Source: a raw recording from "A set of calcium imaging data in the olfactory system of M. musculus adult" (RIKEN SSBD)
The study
In vivo two-photon GCaMP imaging (Olympus FV1000) at several stages of the adult mouse olfactory system, comparing activity during nasal airflow (natural breathing, artificial sniffing or continuous flow) and during odors at several dilutions.

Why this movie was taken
It is one of many trials in a series; a companion condition uses periodic airflow (one artificial sniff per 0.6 s). Here airflow is continuous (inferred from a file label) and the odor is octylamine 1:100 (also inferred); the odor itself may be pulsed. The tissue is olfactory bulb, with signal inferred to come from mitral/tufted cell dendrites in glomeruli. GCaMP brightens when calcium rises; variant not recorded. Both panels show the same 509 x 24 µm strip, 0.66 µm per displayed pixel. Top: gray fluorescence, lightly smoothed. Bottom: dF/F against the 47-52 s mean, 4 µm blur: black no change, red +30%, yellow +80%, white +150% or more, blue -25%, cyan -50%. 207 frames, 0.106 s apart, each the mean of 3 scans, cover 47.0-68.8 s of a 76 s recording. Odor times are not recorded; onset near 54 s is inferred from sampled trials of the series. No motion or bleaching correction; detector offset not subtracted. The recording was not chosen for its content and may be uneventful.

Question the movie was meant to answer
Does fluorescence along the strip change around the inferred odor time under continuous airflow, and if so where, when and in which direction?

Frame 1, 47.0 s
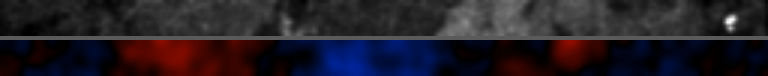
The olfactory bulb is idling before the odor, with calcium already uneven from one patch of neuropil to the next. Each glomerulus collects axons from sensory neurons expressing a single odorant receptor, and these release glutamate onto the apical dendritic tufts of mitral and tufted cells, probably the source of the GCaMP signal here. Depolarisation opens calcium channels and NMDA receptors, so brightness follows excitation, while periglomerular and other interneurons can hold it down. Sensory neurons also respond to air pressure (PMC8007577), so sniffing normally paces the bulb; steady airflow should remove that rhythm, and the experiment asks what octylamine, expected near 54 s, does without it.

At this moment one domain roughly 100 µm wide, about the size of a mouse glomerulus, sits about 10% above its own baseline mean, up to 18% at its brightest, while a similar-sized neighbour sits about 10% below, and a smaller patch farther along is also raised. Such opposite states in adjacent domains argue against a common brightness drift and suggest separate, spontaneously fluctuating glomeruli, though a small depth shift is not excluded. The brighter resting neuropil is largely near its mean, so it probably reflects more indicator or dendrite, not more activity. The compact bright spot, perhaps a cell body, is also near baseline.

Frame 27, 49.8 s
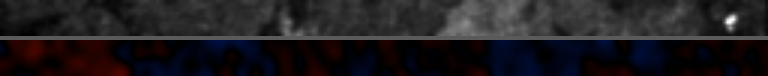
The bulb is still idling before the expected odor, and its calcium fluctuates in brief, domain-sized episodes rather than holding a lasting state. The roughly 100 µm domain that began raised fell below its mean within about 0.4 s, joining its low neighbour, and both were back near baseline by about 48.4 s. It then rose again, to 13% at 49.1 s and 10% at 49.5 s; its neighbour was 8% low at the first rise and slightly raised by the second. So the opposite states in the first frame recur but do not last, and are no fixed contrast between glomeruli. The smaller patch farther along dipped, rose again near 48.0 s, then fell.

Tuft dendrites within a glomerulus share sensory input, and mitral and tufted cells are coupled chemically and through gap junctions (PMC12637039), so a spontaneous burst could lift the whole domain and then let calcium be cleared; such a rapid fall would require a fast indicator. Stable tissue outlines argue against sideways movement, though not small shifts in depth. The weak rise now at one end of the strip is no larger than these swings, so steady airflow has not silenced the tissue, and any odor response must exceed this variability.

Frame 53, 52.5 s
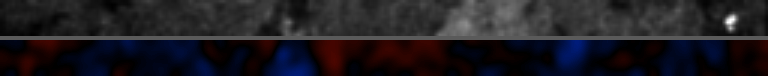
The bulb has still not moved to a new level before the odor; its glomerular neuropil keeps gaining and losing calcium in weak, sub-second episodes. The middle domain rose to about 9% above its mean near 50.1 s, the adjoining brighter neuropil followed to about 5% at 50.3-50.4 s, and by 51.1-51.2 s both had dropped slightly below their means. So neighbouring domains sometimes move together, though only loosely, which qualifies the earlier picture of separate glomeruli: shared input or common inhibition could link them, though a small depth shift could do the same.

Other changes are local. A patch about 35 µm wide, bordering the brighter neuropil, rose to about 10% at 50.6 s and again to 7% near 51.6 s, the second time while that neuropil was low, then fell about 10% below its mean by 52.0 s as its neighbour recovered. This fits a glomerular compartment with its own drive, probably brief dendritic bursts; lateral inhibition is possible but untested here. The middle domain is weakly raised again, 7-8% at 52.2-52.3 s and about 4% now, within the same range, so it is not evidence of early odor arrival.

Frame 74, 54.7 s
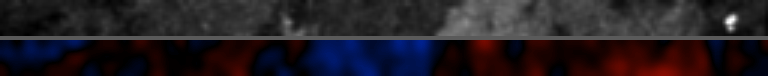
The far domain, beyond the brighter neuropil, now leaves its resting range for the first time, probably the first sign of the odor. Its calcium is about 8% above its mean, up to 14% inside, whereas its average had stayed within 3% of the mean since the movie began. A repeat trial under the same conditions shows the same small rise at the same moment, so a stimulus-locked cause is likelier than a spontaneous episode.

Before that, the bulb kept passing through brief, domain-sized episodes. The brighter neuropil rose to about 10% at 53.2 s, stopping at its far border, and was back at baseline by 53.6 s. By then a domain about 90 µm wide, on the other side of the middle one, had swung from 5% low to 9% raised. Inside it a spot a few micrometres across reached about 20% and faded over roughly half a second, probably a dendrite or small cell body firing a burst amid the shared rise.

The middle domain dipped about 6% at 53.8 s, returned to its mean by 54.1-54.3 s, and is low again, by about 8%, just as the far domain rises. That is still within its spontaneous range, so persistence must decide whether it is odor inhibition.

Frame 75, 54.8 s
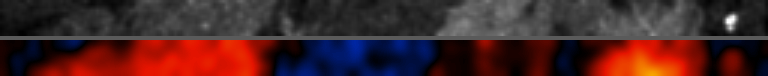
The bulb now produces its first strong, selective excitation, probably the start of the octylamine response. Within one 0.1 s step, the neuropil on the near side of the middle domain goes from about baseline to roughly 30% above its mean in its larger part and nearly 20% in the part beyond, together some 150 µm, wide enough to hold more than one glomerulus. The far domain, which began to rise one step earlier, climbs from 8% to about 33% overall and 55% at its core, far beyond the spontaneous swings described so far.

Two separated domains rising within 0.1 s of each other suggest a common trigger: octylamine probably activates their sensory axons, whose glutamate depolarises the mitral/tufted tufts. The middle domain between them stays about 8% low, with a sharp border, and the brighter neuropil is only weakly raised, so glomerular tuning is a better explanation than a global brightness change. Because the middle domain's present dip began together with the far domain's first rise, odor-driven suppression is possible, though it is still small. A brief depth shift remains possible; persistence over the next frames would make an odor response more secure.

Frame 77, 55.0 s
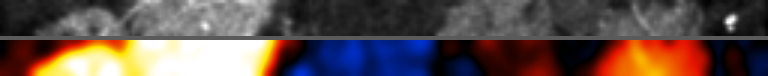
The bulb is now in a strong, selective response, most likely to octylamine: the larger part of the neuropil on the near side of the middle domain climbs from about 30% to roughly 150% above its mean in 0.2 s, and the smaller part to about 120%, far beyond any spontaneous episode. The active tissue resolves into a domed compartment about 55 µm wide and a larger one about 95 µm wide, separated by a thin, dimmer cleft, probably two glomeruli recruited almost together. Small dark holes in the dome could be unlabelled cell bodies or vessels among excited dendrites. Stable outlines and nearly unchanged neighbours make a depth shift unlikely.

The far domain behaves differently: it led, peaked at 54.9 s near 60% overall and 85% at its core, where a curved process, probably a dendrite, stood out, and has already eased. Different receptor affinity, earlier sensory input or local inhibition could explain this. The middle domain sinks further, to about 13% low, below any of its earlier dips. Since this sustained dip began as the far domain first rose, it fits odor-driven suppression, either lateral inhibition or reduced sensory input.

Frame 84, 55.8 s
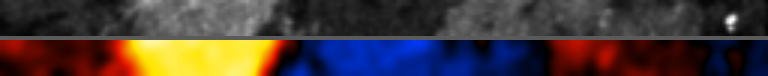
The two compartments recruited together now part ways, which strengthens the view that they are separate glomeruli. The dome held near 125% until 55.1 s, then dropped to about 40% by 55.5 s and is now only about 10% raised. Its larger neighbour sagged to roughly 70% at 55.5 s, then recovered to about 110% at 55.7 s. Calcium clearance would lower both, so the larger glomerulus is probably still being driven, while the dome's drive has waned through adaptation, presynaptic inhibition or tuft inhibition.

The far domain fell to baseline by 55.3 s, fired again to about 40% at 55.6 s, and is fading once more. The curved process did not stand out this time; a small hooked process at the near edge was brightest instead, suggesting that different dendrites dominated the second burst. The larger glomerulus re-rose just after it, so a shared input is likely; the airflow is steady, but the odor itself may arrive in pulses.

The middle domain has stayed 11-16% low since 55.0 s, deeper and longer than its spontaneous dips, which makes sustained suppression more plausible.

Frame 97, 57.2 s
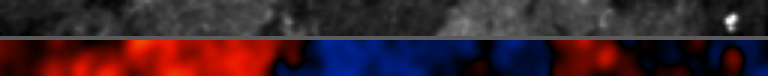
The odor-activated glomeruli now fire in repeated pulses. The far domain, about 5% above its mean at 56.0 s, jumps to about 37% at 56.2 s, returns to baseline by 56.4 s and fires again to about 25% at 56.7 s. With its bursts at 54.9 and 55.6 s, that is one about every 0.6 s. The larger glomerulus also pulses, to about 75% near 56.3 and 56.9 s, but keeps 25-45% between peaks, so its drive probably outlasts each cycle.

Pulsed odor delivery is the likeliest pacemaker, since mitral/tufted cells can follow odor pulses at 2 Hz (PMC9145232). The same glomeruli showed no 0.6 s rhythm before the odor, as breathing or artificial sniffs should have caused; under periodic airflow the larger glomerulus already swings by about 15% before odor. The repeat trial bursts at the same times, which a free-running breath or circuit rhythm would not. The tissue just inside the far domain is raised between its bursts and back at baseline as it fires, consistent with alternating inhibition or a later-responding compartment. The dome fell to baseline, then rose to about 20% by 57.2 s, so it is not permanently shut off. The middle domain stays 10-17% low throughout, without strong pulses, favouring tonic suppression over repeated inhibition.

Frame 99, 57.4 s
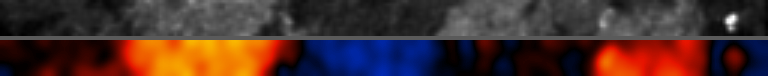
The odor-activated glomeruli fire another pulse, and their excitation is not simply spreading evenly. The larger glomerulus climbs from about 25% to 57% above its mean in 0.2 s. The far domain goes from near baseline to about 27%, roughly 0.65 s after its last burst, so the 0.6 s rhythm continues. An odor pulse reaching both sets of sensory axons would explain the shared timing; the repeat trial fires at the same moment.

Inside the far domain, the hooked process at the near edge starts from a higher level, about 15%, and rises to about 35% together with the rest, staying brightest as in the 55.6 s burst. Probably the dendrites there receive stronger drive or hold calcium longer between pulses. The tissue bordering that edge and the dome do the reverse: they lose their weak rise, from 12% to baseline and from 20% to under 10%, as the larger pulses build. They therefore peak in the opposite part of the cycle, which fits later sensory input or inhibition by their strongly driven neighbours. The middle domain stays about 12% low without strong pulsing.

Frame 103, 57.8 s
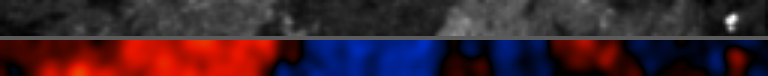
The glomeruli are firing in sequence within one cycle rather than as a single pulse. The larger glomerulus keeps rising to about 80% above its mean at 57.5 s while the far domain is already fading, reaching baseline by 57.6 s and then dipping about 7% below it. Its quick return fits brief drive or early inhibition. The larger glomerulus still holds about 27% at 57.8 s, consistent with more lasting input.

Two other regions follow. The dome climbs to about 22% as its larger neighbour falls. A rounded patch roughly 40 µm wide beside the far domain rises to about 20%, and 30% at its brightest, at 57.7 s, after that domain goes quiet, then eases. Both therefore lag the far domain by about 0.3 s, half a cycle. Different receptor latencies, or release from neighbours' inhibition, could set this order.

The brighter neuropil dips by about 11% and recovers to within 3% by 57.8 s, while the middle domain stays 13-17% low.

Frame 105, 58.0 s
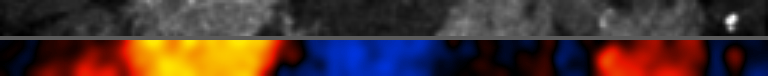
The two strongly responding glomeruli fire again on schedule, and the far domain leads. Its calcium jumps from about baseline to 18% in the first 0.1 s, then levels off at 20%. The larger glomerulus gains less in that step than in the next, going from 27% to 43% and then to about 70%. Slower receptor recruitment or longer-lasting sensory input could explain its later, larger rise.

The far domain's six bursts since 54.9 s average about 0.6 s apart. That matches the artificial sniff interval of the companion condition, so the odor is probably released by the same clock while the air flows steadily. The continuous-flow label still holds up, because trials with periodic airflow show this rhythm before any odor and this one did not.

The hooked process at the far domain's near edge again rises highest, to about 40% at its brightest, so these dendrites probably receive stronger drive. The neighbouring tissue, raised between bursts, drops slightly below baseline as the far domain fires, which fits alternating inhibition or different input timing. The dome fades only slightly. The middle domain stays about 15% low through another cycle, still favouring tonic suppression.

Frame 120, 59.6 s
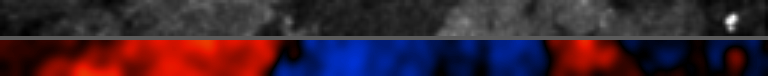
The bulb keeps cycling through the probable octylamine response, and both main responders complete two more pulses. The far domain rises to about 18% at 58.5 s and 23% at 59.2 s, falling 5-8% below its mean between them, and its near-edge process stays strongest. These bursts are well below the 60% of the first, but no longer shrinking from cycle to cycle, so early adaptation has levelled off. The larger glomerulus falls from about 80% to 35% by 58.4 s, returns to about 75% at 58.7 s, sags to 33% by 59.0 s, reaches 75% again at 59.3 s, then falls to about 25% by 59.6 s. So it can still be strongly re-excited.

The tissue beside the far domain is raised to 15-20% at 58.9-59.0 and 59.6 s, when that domain is at or below baseline. The dome is also highest, near 27-29%, between the main pulses, and the brighter neuropil dips about 10%. Breathing-linked depth shifts are a poor explanation: this alternation was absent before the odor, the repeat trial shows it in the same phase, and the compact spot keeps its brightness. Alternating inhibition or later sensory input fits better. The middle domain remains about 15% low.

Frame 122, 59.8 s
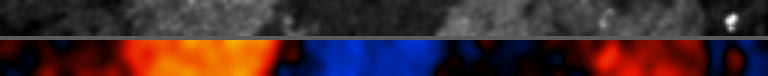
The two main odor-responsive glomeruli fire again, the far domain first. In the first 0.1 s, it goes from just below baseline to about 14% above its mean out to its far border, with the near-edge process strongest at about 28%, while the larger glomerulus gains only a few percent, from 25% to 29%. The larger glomerulus then jumps to about 50% almost uniformly, while the far domain gains little. This repeats the order at 58.0 s, so a consistent difference in receptor recruitment or sensory input timing is likely. The far domain's bursts have settled near 20%, about a third of its first, as expected if sensory or tuft adaptation acted mainly on the early pulses.

The dome falls from about 20% to 9% and the tissue beside the far domain from 18% to 4% over the same 0.2 s, and the brighter neuropil recovers to about baseline. Alternating inhibition or a later-responding set of sensory inputs could explain these weaker changes. The larger glomerulus's delayed, sharply bounded surge fits its own neural drive. The middle domain remains about 15% low.

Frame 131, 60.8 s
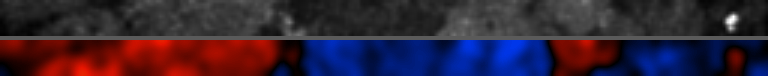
The larger glomerulus is still pulsing on top of a shrinking floor of excitation, completing another cycle about 0.6 s after the last. Its calcium falls from about 60% to 24% above its mean by 60.1 s, climbs to about 70% at 60.4 s, then drops to 18% by 60.8 s, the lowest trough yet. The far domain again leads: it peaks at only about 17% at 60.3 s and is at baseline by 60.5 s, while the larger glomerulus stays high. That lag fits slower or longer-lasting sensory input.

The weaker alternation continues. By 60.8 s the brighter neuropil has dipped about 16% and the far domain about 8%, while the dome and the rounded patch beside the far domain have risen to about 20% and 13%; at the 60.3 s peak the same regions stood in the reverse order. The hooked process at the patch's border brightens with the far domain's burst and dims afterwards, as an active dendrite would. Tissue position changes by no more than about 0.1 µm with this rhythm, and the compact spot keeps its brightness, so neural alternation is likelier than movement. The middle domain stays 11-17% low in every phase.

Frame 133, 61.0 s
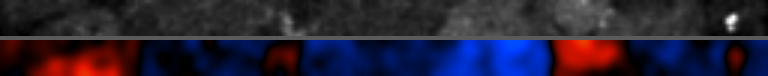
The larger glomerulus has lost the sustained excitation that carried it between pulses. Its calcium falls from about 18% above its mean to 5% in 0.1 s, then to just below baseline, the first trough since the response began to lose that floor. Sensory drive has probably stopped because the odor ended, although tuft inhibition could also silence it; a repeat trial falls silent at the same moment, which argues against a chance lapse.

The next pulse is due about now, yet the far domain, which usually leads, stays about 5% below baseline. The dome holds 20-25%, up to 40% at its brightest, sharply bounded at the cleft, so the fall is confined to one glomerulus. Meanwhile, the rounded patch beside the far domain rises to about 22% and the brighter neuropil sinks to about 19% low, a deepening of the usual trough pattern. The repeat trial shows the same combination, so these are probably stimulus-locked offset responses, one of excitation and one of suppression, rather than tissue movement.

The middle domain eases from 11% to 7% low, as expected if the larger glomerulus's activity had been inhibiting it, but the change is small. A pulse within the next half second would favour a delayed cycle over odor offset.

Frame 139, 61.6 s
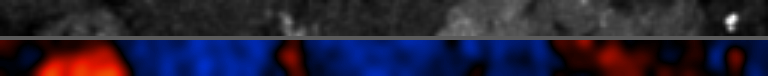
The larger glomerulus misses its expected pulses and stays quiet, so loss of odor drive now looks far likelier than a delayed cycle. Its calcium sinks from just below baseline to 10-13% below its mean by 61.2 s and stays there, perhaps through lingering inhibition, hyperpolarisation of its tufts or reduced sensory release.

The dome instead holds about 27% through 61.6 s, 40-50% at its brightest. It used to rise with the patch beside the far domain, but that patch, still above 20% at 61.3 s, fades to about 4% by 61.6 s as the brighter neuropil recovers to about 7% low. The patch is rounded and sharply bordered, so it is probably a small glomerulus with a brief offset response, while the dome's is longer. Release from a neighbour's inhibition is an alternative. Offset responses are known in juxtaglomerular neurons of the mouse bulb (PMC3578271), so the bulb can signal an odor's end.

The far domain creeps only to about 4%, patchily, without its usual sharp burst. The middle domain eases to about 5% low by 61.4 s, then sinks again to 11%, so its partial release was not lasting; ongoing inhibition by the silent larger glomerulus looks less likely.

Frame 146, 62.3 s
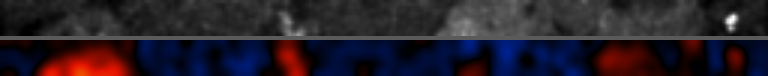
The loss of rhythmic odor drive now looks real: the larger glomerulus, about 13% below its mean until 61.9 s, eases to about 5% low by 62.3 s without firing, so it has missed at least two cycles. Odor offset therefore fits better than a delayed cycle.

The middle domain finally breaks its long suppression. It climbs from about 11% low at 61.6 s to about its mean at 61.9 s and 5% above it at 62.1 s, across the domain up to the border with the brighter neuropil, then returns to about 4% low. Its neighbours stay low, which argues against depth movement. Coming about 1 s after the larger glomerulus fell silent, this is mainly recovery as inhibition or sensory suppression wears off; any rebound above the mean is within spontaneous size.

The dome dips briefly to 17% near 62.0 s and recovers to about 23%, so its late excitation persists. The far domain's near-edge process stays about 10% raised without its sharp bursts.

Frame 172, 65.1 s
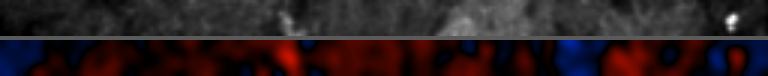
The bulb is settling back toward its pre-odor state as the late excitation and lingering suppression wear off. The dome's calcium falls from about 23% to 12% above its mean by 62.6 s, holds 10-14% until 64.4 s, then fades to about 3% by 65.1 s. Most of the early drop came while the larger glomerulus was still 5-10% low, which weakens release from that neighbour's inhibition as the dome's driver; a waning late sensory input or off response fits better.

The larger glomerulus climbs from its low to about 9% at 64.1 s, then eases to about 3%. This could be mild rebound, but it is within spontaneous size. The middle domain swings 7-8% either way, so its tonic suppression has ended; it is low at 64.1 s but weakly raised together with the larger glomerulus afterwards, arguing against fixed mutual inhibition.

The far domain and its near-edge process mostly stay 5-10% raised. The compact spot's 64.7 s brightening comes with a sideways shift of the tissue that reaches about 2 µm at 64.9 s, so it is movement, not firing, and the brighter neuropil's brief return to just above its mean then should not be read as neural.

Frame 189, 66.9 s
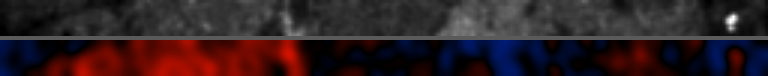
The larger glomerulus re-excites weakly, so the bulb is not simply settling after the probable odor response, as I suggested. Its calcium climbs to about 16% above its mean by 65.6 s, lapses to baseline at 66.0 s, then rebuilds to 16-18% by 66.5-66.9 s. The rise now includes much of the dome, at about 13%, spanning roughly 150 µm but stopping at the middle domain, which was itself raised to about 10% at 65.8 s and 8% at 66.5 s and ends near baseline.

Joint recruitment suggests shared input, perhaps residual octylamine or spontaneous sensory activity. The repeat trial also shows a weak rise of the larger glomerulus in this late period. It is slower and far weaker than the 55 s response, and near spontaneous amplitude, so a new odor response is not established. The brighter neuropil is mostly about 5% low but does not mirror the rise: at 66.0 s it is low while the larger glomerulus is quiet. That weakens, without excluding, depth movement.

The bright process at the border with the middle domain stays almost 30% raised at its brightest, probably through slight displacement rather than sustained firing, since the tissue remains shifted by 0.5-1 µm. The far domain's near-edge process fades to about 3%.

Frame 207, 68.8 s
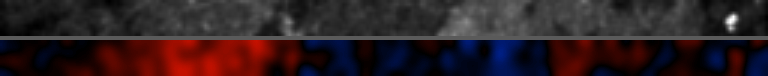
The larger glomerulus keeps its weak late excitation to the end of the movie, with brief lapses. Its calcium is about 18% above its mean at 67.1 s, drops to 5% by 67.5 s, recovers to 18% at 67.7 s, sags to about 10% around 68.0-68.4 s and returns to about 18% by 68.8 s. The dome lapses with it at 67.5 s but stays at only 3-9% afterwards, so their joint recruitment was temporary.

During the 67.5 s lapse the middle domain is raised about 7%, then returns to or just below its mean. Opposite drive is possible, but swings of this size also occurred before the odor; the tissue did not visibly jump at that moment, so movement is not needed to explain it. The persistent weak rise probably reflects residual or spontaneous sensory input, though slow drift is possible: the brighter neuropil keeps a fixed band about 10% low, and the compact spot stays raised beside low flanks, as expected from tissue still displaced by 0.5-1 µm since the odor period. Nothing here approaches the 55 s response or resumes its 0.6 s rhythm.

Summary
In each olfactory bulb glomerulus, sensory axons expressing one receptor excite mitral/tufted tufts, whose calcium GCaMP reports; interneurons limit that excitation. From 47 to about 54.6 s, domains fluctuated briefly, mostly within 10-15% of their means and without a regular rhythm. The far domain began to rise at 54.7 s. By 55.0 s a larger glomerulus reached about 150% and its dome-shaped neighbour about 125%; the far domain peaked near 60%, 85% at its core. The dome soon fell. The larger glomerulus and far domain pulsed every 0.6 s until about 60.5 s, ten far-domain bursts in all, the far domain leading by about 0.1 s. The dome and a small patch beside the far domain rose between pulses. The larger glomerulus kept raised calcium between pulses, consistent with lasting sensory drive. The middle domain stayed about 15% low through the pulses and recovered by 62 s. Near 61 s the larger glomerulus lost its excitation and dipped below its mean, while the dome held about 27% and the patch rose briefly, then both faded. From about 65.5 s the larger glomerulus was weakly raised, without resuming its rhythm.

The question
Yes. Soon after the inferred onset, the larger glomerulus, dome and far domain brighten, from 54.7-54.8 s and unmistakably by 55.0 s, far beyond the swings at 47.0 s. The middle domain darkens from 54.7 s, below any pre-odor dip by 55.0 s. At 58.0 s the larger glomerulus and far domain still pulse and the middle domain is low; by 61.0 s the larger one is at or just below baseline, while the dome and patch are raised. A repeat trial under the same conditions shows the same places, directions and times, so this is stimulus-locked rather than chance. Trials with periodic airflow show a 0.6 s rhythm before odor and this one does not, so the continuous-airflow label is supported and the rhythm during the response probably comes from pulsed odor. Attribution to octylamine is still inferred: odor times are not recorded and no blank trial was available.

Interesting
First, steady air does not abolish rhythm: the main responders follow a 0.6 s beat only during the response, with the far domain ahead of the larger glomerulus and the dome and patch half a cycle later. Pulsed odor is the likely clock; I am confident of the timing, which repeats across trials, less of why glomeruli differ. Record valve times and odor concentration at the nose, vary the pulse interval, and image sensory axon terminals.

Second, airflow seems to gate glomeruli differently. With periodic airflow the brighter neuropil pulses to about 55% during the odor and the larger glomerulus to about 140%; here the first stays within about 10% of its mean, mostly just below it, and the second reaches about 75%. Odor and pressure inputs may add, or steady flow may adapt sensory axons or engage inhibition; confidence is moderate, with two trials per condition. Vary flow and odor independently, with blanks.

Third, the middle domain stays low through every pulse in all four trials. Lateral inhibition or reduced sensory release could do this; other work found suppressed mitral/tufted calcium nearly always matched by suppressed glutamate input (PMC8059884), which favours the latter. Image glutamate and calcium together, then block inhibition. The dome's and patch's offset responses deserve the same test with varied odor durations.

